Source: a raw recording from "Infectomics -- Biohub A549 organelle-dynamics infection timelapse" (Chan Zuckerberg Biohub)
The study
An archive of live A549 human lung adenocarcinoma cells carrying fluorescent reporters, filmed on the Mantis label-free and light-sheet microscope with or without flavivirus. With this marker, 16 fields have Zika virus (well B2) and 4 are uninfected (well A2).

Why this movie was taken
It is one of the Zika fields (MOI 5), part of a systematic collection and not chosen for any event; fields of one well may overlap. Left: light-sheet fluorescence, green = SEC61B (endoplasmic reticulum), magenta = pAL17 (viral infection reporter). The archive labels the plate G3BP1; SEC61B is inferred from the plate's name and signal pattern. From general knowledge, not the record, such sensors are anchored in the ER and move into the nucleus when cut by the viral protease. Right: label-free phase, same field, one plane. 67 frames, 30 min apart, 3 to 36 h after infection (archive's 'hours post perturbation' taken as the first frame); 0.227 µm per pixel. Fluorescence is a projection that may not span the whole cell depth, at fixed contrast, gamma 0.7; the brightest parts can saturate. No correction for bleaching, drift or focus.

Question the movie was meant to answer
Do the reporter's distribution, the ER and cell shape change over time after Zika virus is added, and if so when and in which cells?

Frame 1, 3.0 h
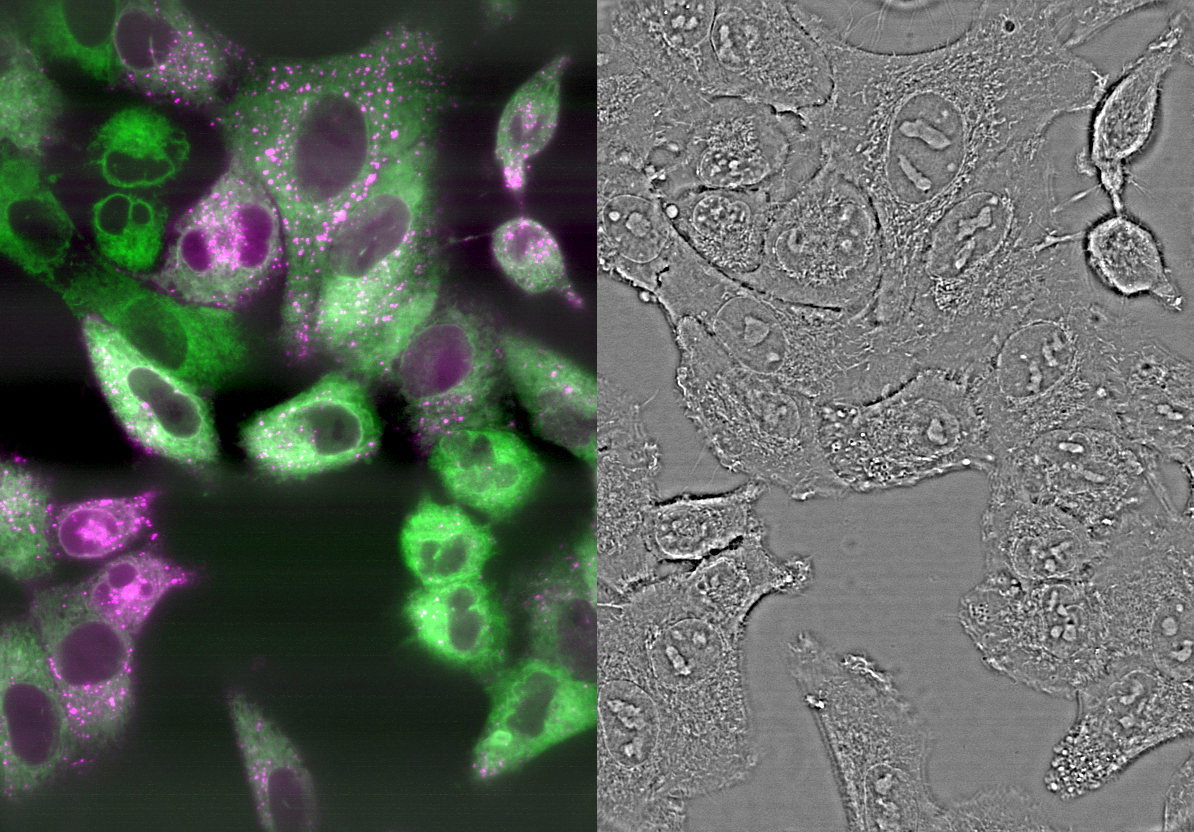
These are A549 lung epithelial cells, spread in a patchy sheet, whose ER is both a protein factory and the organelle Zika takes over. SEC61B, part of the channel that feeds new proteins into the ER, marks that membrane as a cytoplasmic haze continuous with the nuclear envelope, seen as sharp rims around several nuclei. In flaviviruses generally, the viral polyprotein is made and cut at the ER, and genome copying occurs in remodelled ER pockets. pAL17 is presumably ER-anchored until the viral protease frees it to enter the nucleus.

At 3 h the cells look structurally healthy: most are flat, with intact nuclear outlines and prominent nucleoli in phase, and no ER mass beside the nucleus stands out as clearly virus-induced. Expression is very uneven. Some cells show strong SEC61B with little pAL17, so they may be unable to report infection. Others carry many pAL17 puncta, perhaps reporter aggregates or endolysosomal accumulations, rather than an even ER pattern. A few nuclei, including both lobes or nuclei of one cell in the upper cluster, already hold diffuse pAL17. Because this is early for abundant protease, that is probably background leakage. At MOI 5 most cells should have met virus, but the useful test is each cell's nuclear signal rising from its own baseline.

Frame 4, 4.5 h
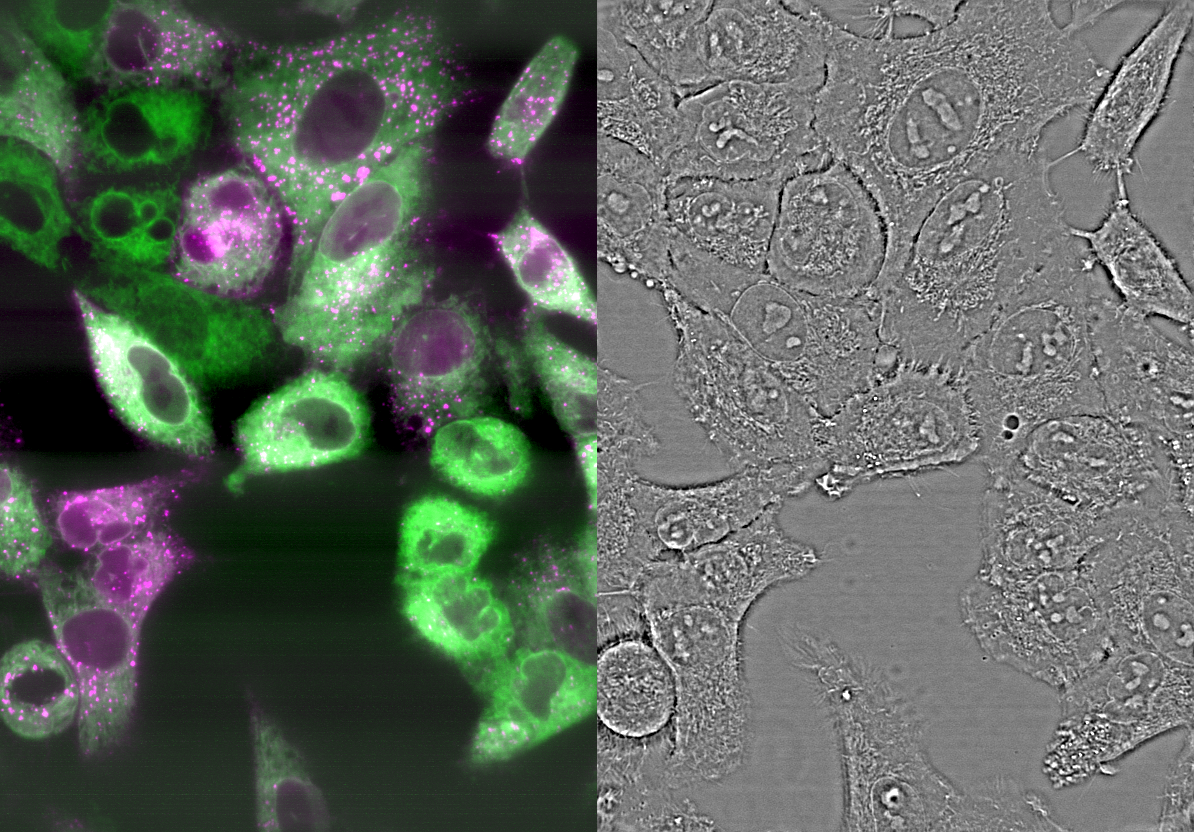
The clearest change is cell-cycle driven rather than viral: the cell at the lower left edge of the sheet appears to enter mitosis. It is flat with an intact oval nucleus at 3.5 h, rounded with its nuclear outline disrupted at 4.0 h, and by 4.5 h a sphere in phase. Its SEC61B-marked ER and pAL17 puncta now form a ring around an irregular dark centre, as expected when the nuclear envelope breaks down and ER is excluded from the chromosomes and spindle. Division itself is not yet visible.

The two small cells joined by a thin bridge are probably recently divided daughters. Both re-spread over this interval, the lower one from nearly round to angular, while the bridge persists.

Elsewhere, pAL17 puncta shift and cluster, but nuclear signal stays near each cell's baseline. The lower daughter's nucleus looks more evenly filled, but spreading, or reporter trapped as the nucleus reformed, could explain that. No cell yet gives convincing evidence of viral protease activity.

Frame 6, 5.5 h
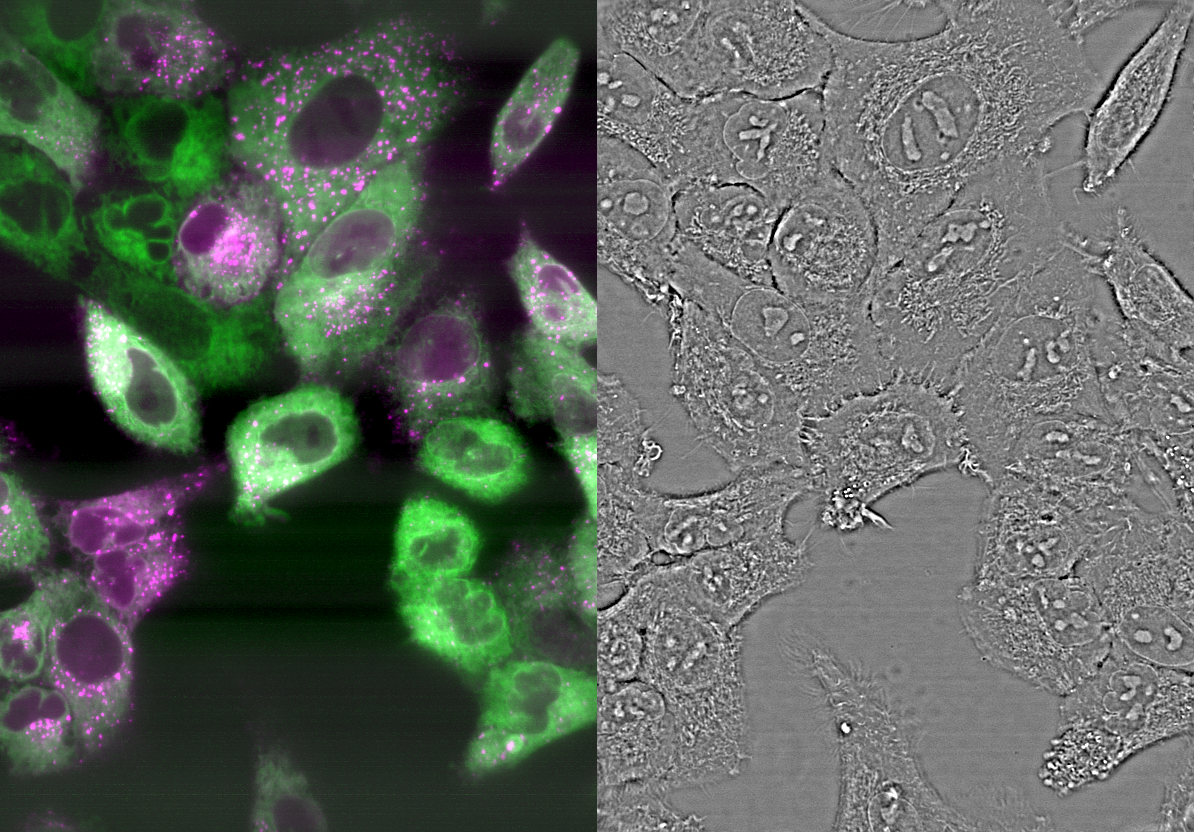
The mitotic cell at the lower left edge has now divided, confirming the earlier reading. Two daughters are already separated at 5.0 h, and by 5.5 h both have flattened, with SEC61B-marked rims around lobed nuclei and nucleoli visible again in phase. ER membrane rewraps the chromosomes as the nuclear envelope reforms, so this fast ER change is cell-cycle driven. Each daughter's pAL17 puncta, spread around a ring before division, are gathered into a tight cluster beside or over its nucleus. Such gathering would fit dynein-driven transport toward the centrosome, as endolysosomes do, although aggregates can collect there too. Faint pAL17 in the lower daughter's nucleus may be soluble reporter taken in as the envelope closed.

The bridge between the two small cells is gone by 5.0 h, through late abscission or simple breakage, and they are now apart.

In the rounded upper cell, a nucleus with nucleoli becomes clear in phase as puncta bunch beside it. Its nuclear pAL17 was already high. No nondividing cell shows a convincing nuclear rise, so viral protease activity remains undetected.

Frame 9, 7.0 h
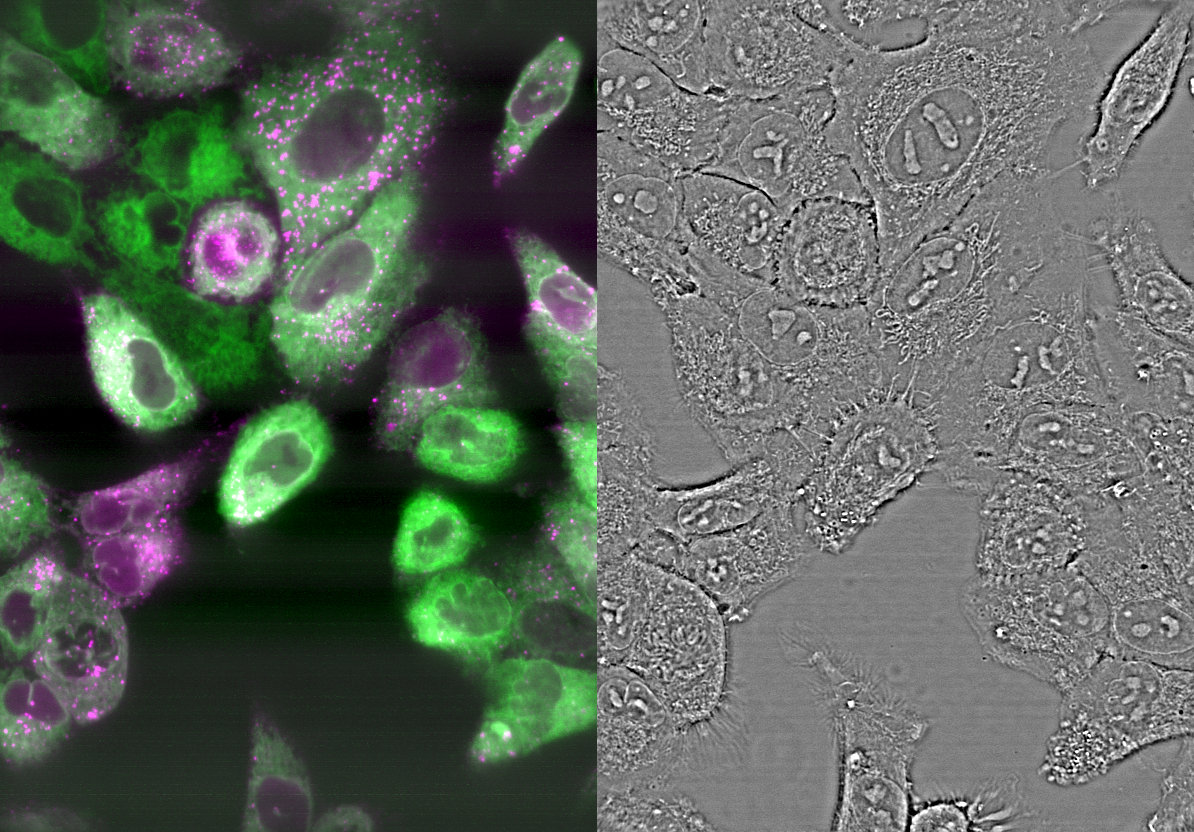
A second cell at the lower left, next to the new daughters, is probably entering mitosis. Its pAL17-filled nucleus is still a smooth, bounded disc at 6.5 h. By 7.0 h that boundary is gone, puncta lie among irregular dark areas where the nucleus was, and phase shows a rounded margin with fine fibres still attached to the substrate. This is best explained by nuclear envelope breakdown, which would let soluble nuclear reporter mix with the cytoplasm. Losing nuclear pAL17 this way therefore says nothing about infection.

The rounded upper cell contracts further, its puncta gather over an indented nucleus, and its nucleoli fade from phase. Late G2 or prophase would fit, but so would stress-related rounding. Its nucleus still holds pAL17, so complete envelope breakdown is not evident.

The SEC61B-bright cell at the gap's upper edge pulls in its trailing process, becoming oval as its ER follows: ordinary motility. No nondividing cell shows a convincing nuclear pAL17 rise or virus-like ER remodelling.

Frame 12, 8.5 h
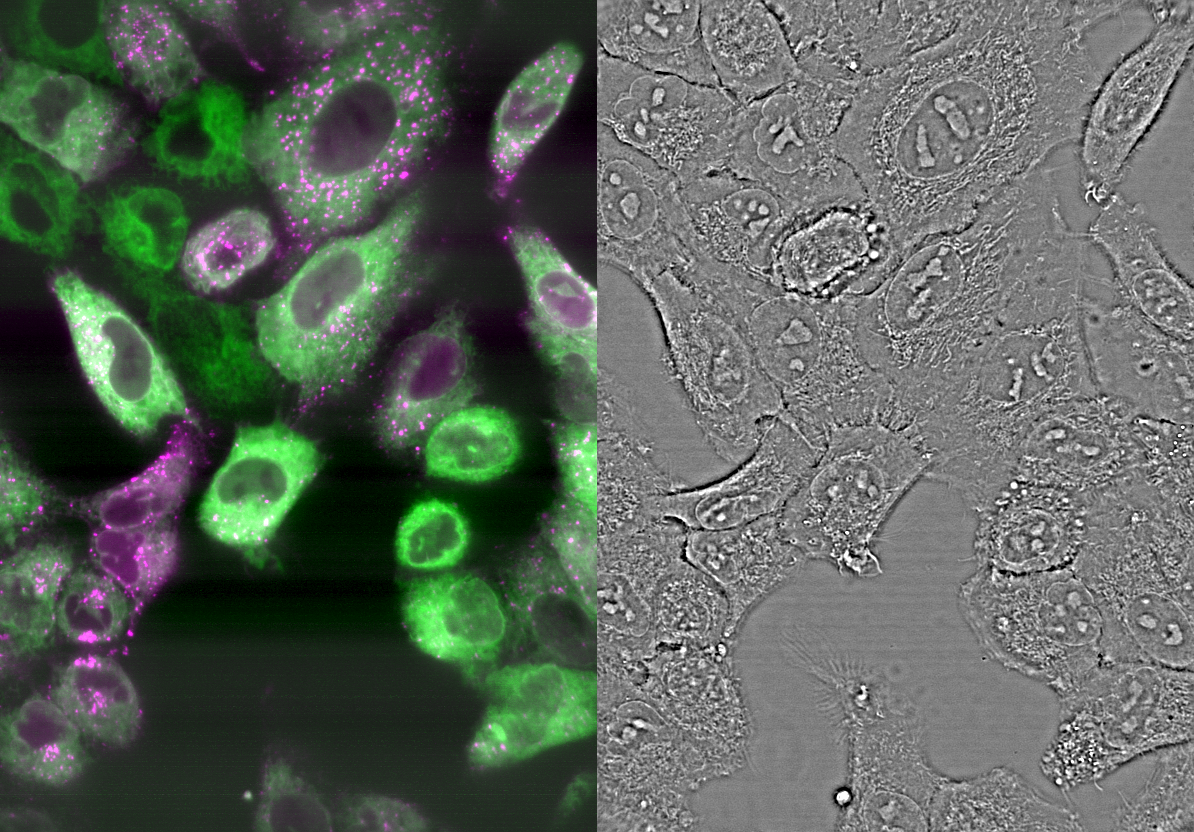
Two divisions dominate, and both support the earlier mitotic readings. The second lower-left cell is a sphere at 7.5 h, with SEC61B-marked ER ringing a dark centre. It is two small daughters by 8.0 h, and by 8.5 h they have flattened and ER surrounds their new nuclei. Many pAL17 puncta gather where the sisters face each other, perhaps carried along remaining midzone microtubules.

The rounded upper cell was also preparing to divide. Its nucleus is still a smooth disc at 7.5 h. By 8.0 h it has lost its diffuse pAL17, puncta surround an irregular dark area, and ER forms concentric layers in a spherical cell, as expected after envelope breakdown. At 8.5 h the cell elongates and blebs, mainly at one end. This suggests anaphase, when polar blebs release cortical pressure, but separated chromosomes are not visible and early death remains possible.

The nucleus right of centre narrows and looks denser in places, yet its total pAL17 falls by about a fifth from 7.0 to 8.5 h, so the apparent density is shape rather than protease release. Continued division shows infection has not broadly blocked mitosis.

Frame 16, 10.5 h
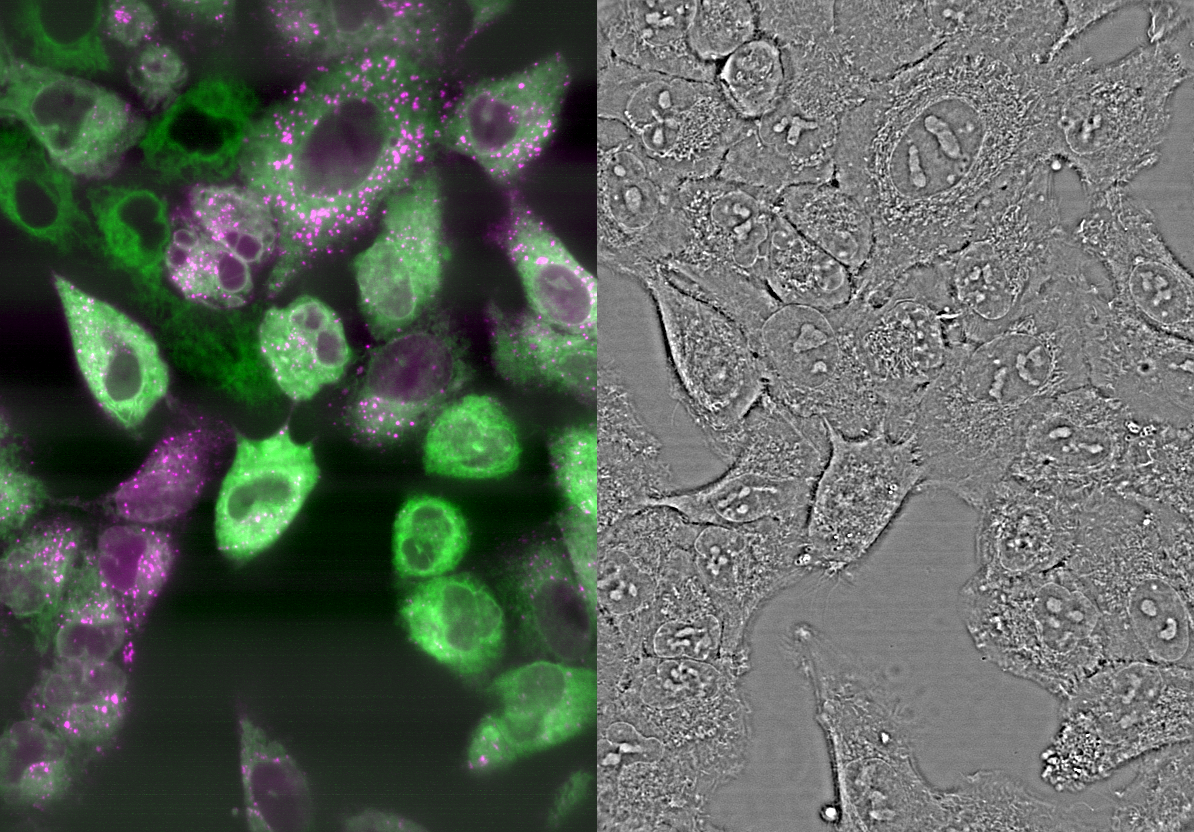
Mitosis remains the main activity, and the blebbing upper cell was dividing, not dying: two daughters are present at 9.0 h. By 10.5 h, SEC61B-marked ER outlines several rounded, pAL17-filled compartments in this pair. These are probably lobed nuclei, though mis-segregated chromosomes enclosed as micronuclei would look similar. The reporter returns during nuclear rebuilding, so import of already soluble pAL17 explains it without viral protease.

The large central cell follows a similar path. Its nucleoli fade and its nucleus loses diffuse pAL17 by 9.0 h. It contracts on retraction fibres at 9.5 h and is two cells by 10.0 h. At 10.5 h the lower daughter has several ER-bounded compartments, the upper one oval nucleus. A third cell, at the upper left, rounds at 9.5 h, elongates and blebs at 10.0 h, and appears divided at 10.5 h.

The nondividing nucleus right of centre broadens again while its total pAL17 stays about level, so it too gives no sign of reporter release. Convincing protease activity or virus-like ER remodelling is still absent.

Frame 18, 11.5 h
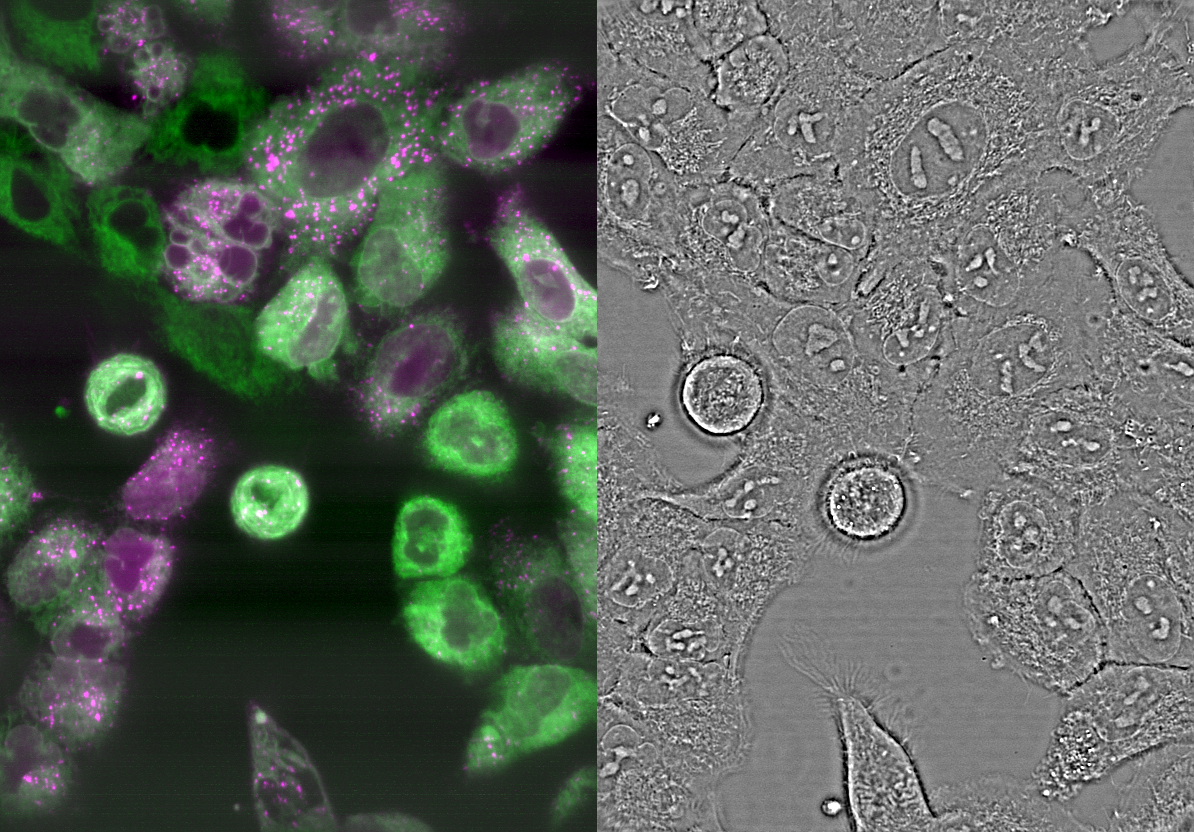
Two SEC61B-bright cells bordering the gaps enter mitosis almost together. Both are flat with intact nuclei at 10.5 h, ovoid with broken nuclear outlines at 11.0 h, and spheres by 11.5 h. Their ER now lies in concentric layers around a dark core, narrow and bar-like in the left cell. This fits prometaphase or metaphase, with ER kept off the chromosomes and spindle, though the chromosomes are unlabelled. The cell at the gap's lower edge contracts on a fan of retraction fibres and loses its clear pAL17-filled nucleus, so it is probably following.

In the lower daughter of the large central cell, the separate compartments now show as one elongated, folded outline. That could be a lobed, re-expanding nucleus or several compartments overlapping in the projection. The upper pair still has several distinct compartments, leaving mis-segregation possible.

The lower-left nucleus beside the dividing families looks somewhat richer in pAL17, but from an already high baseline; it needs to persist before protease is implied. No virus-like ER mass is evident.

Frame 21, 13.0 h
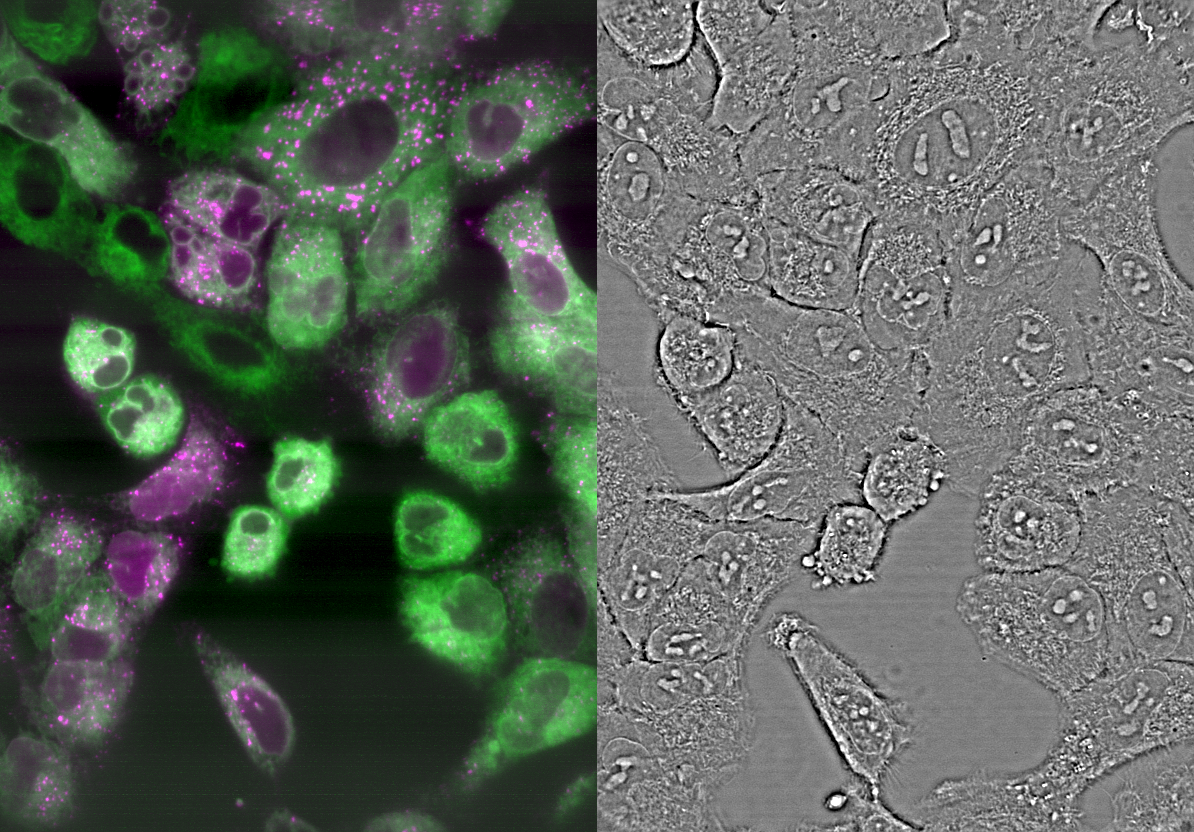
Four cells go through or complete mitosis, so division and early G1 nuclear rebuilding dominate. The left SEC61B-bright cell is already two cells at 12.0 h, each with a dark, ER-free bar that fits separated chromosomes. Its neighbour is then furrowing and blebbing, and splits into two spheres by 12.5 h. By 13.0 h, ER membrane outlines smooth nuclear compartments in both pairs, several of them lobed or multiple, while the daughters remain rounded.

The cell at the gap's lower edge is a sphere at 12.0 h with ER around a dark centre. At 12.5 h it tapers to a thin neck, probably an intercellular bridge to a sister at the field's edge. By 13.0 h it has spread, and pAL17 fills its nucleus, fast enough to be import of soluble reporter. At the upper-left corner, a pAL17-poor cell retracts at 12.5 h and is round on retraction fibres by 13.0 h, its clear nucleus replaced by layered ER, so it is probably entering mitosis too.

The large central cell's lower daughter again shows several rounded compartments; the upper pair's also persist. Nondividing nuclei show no convincing sustained pAL17 rise.

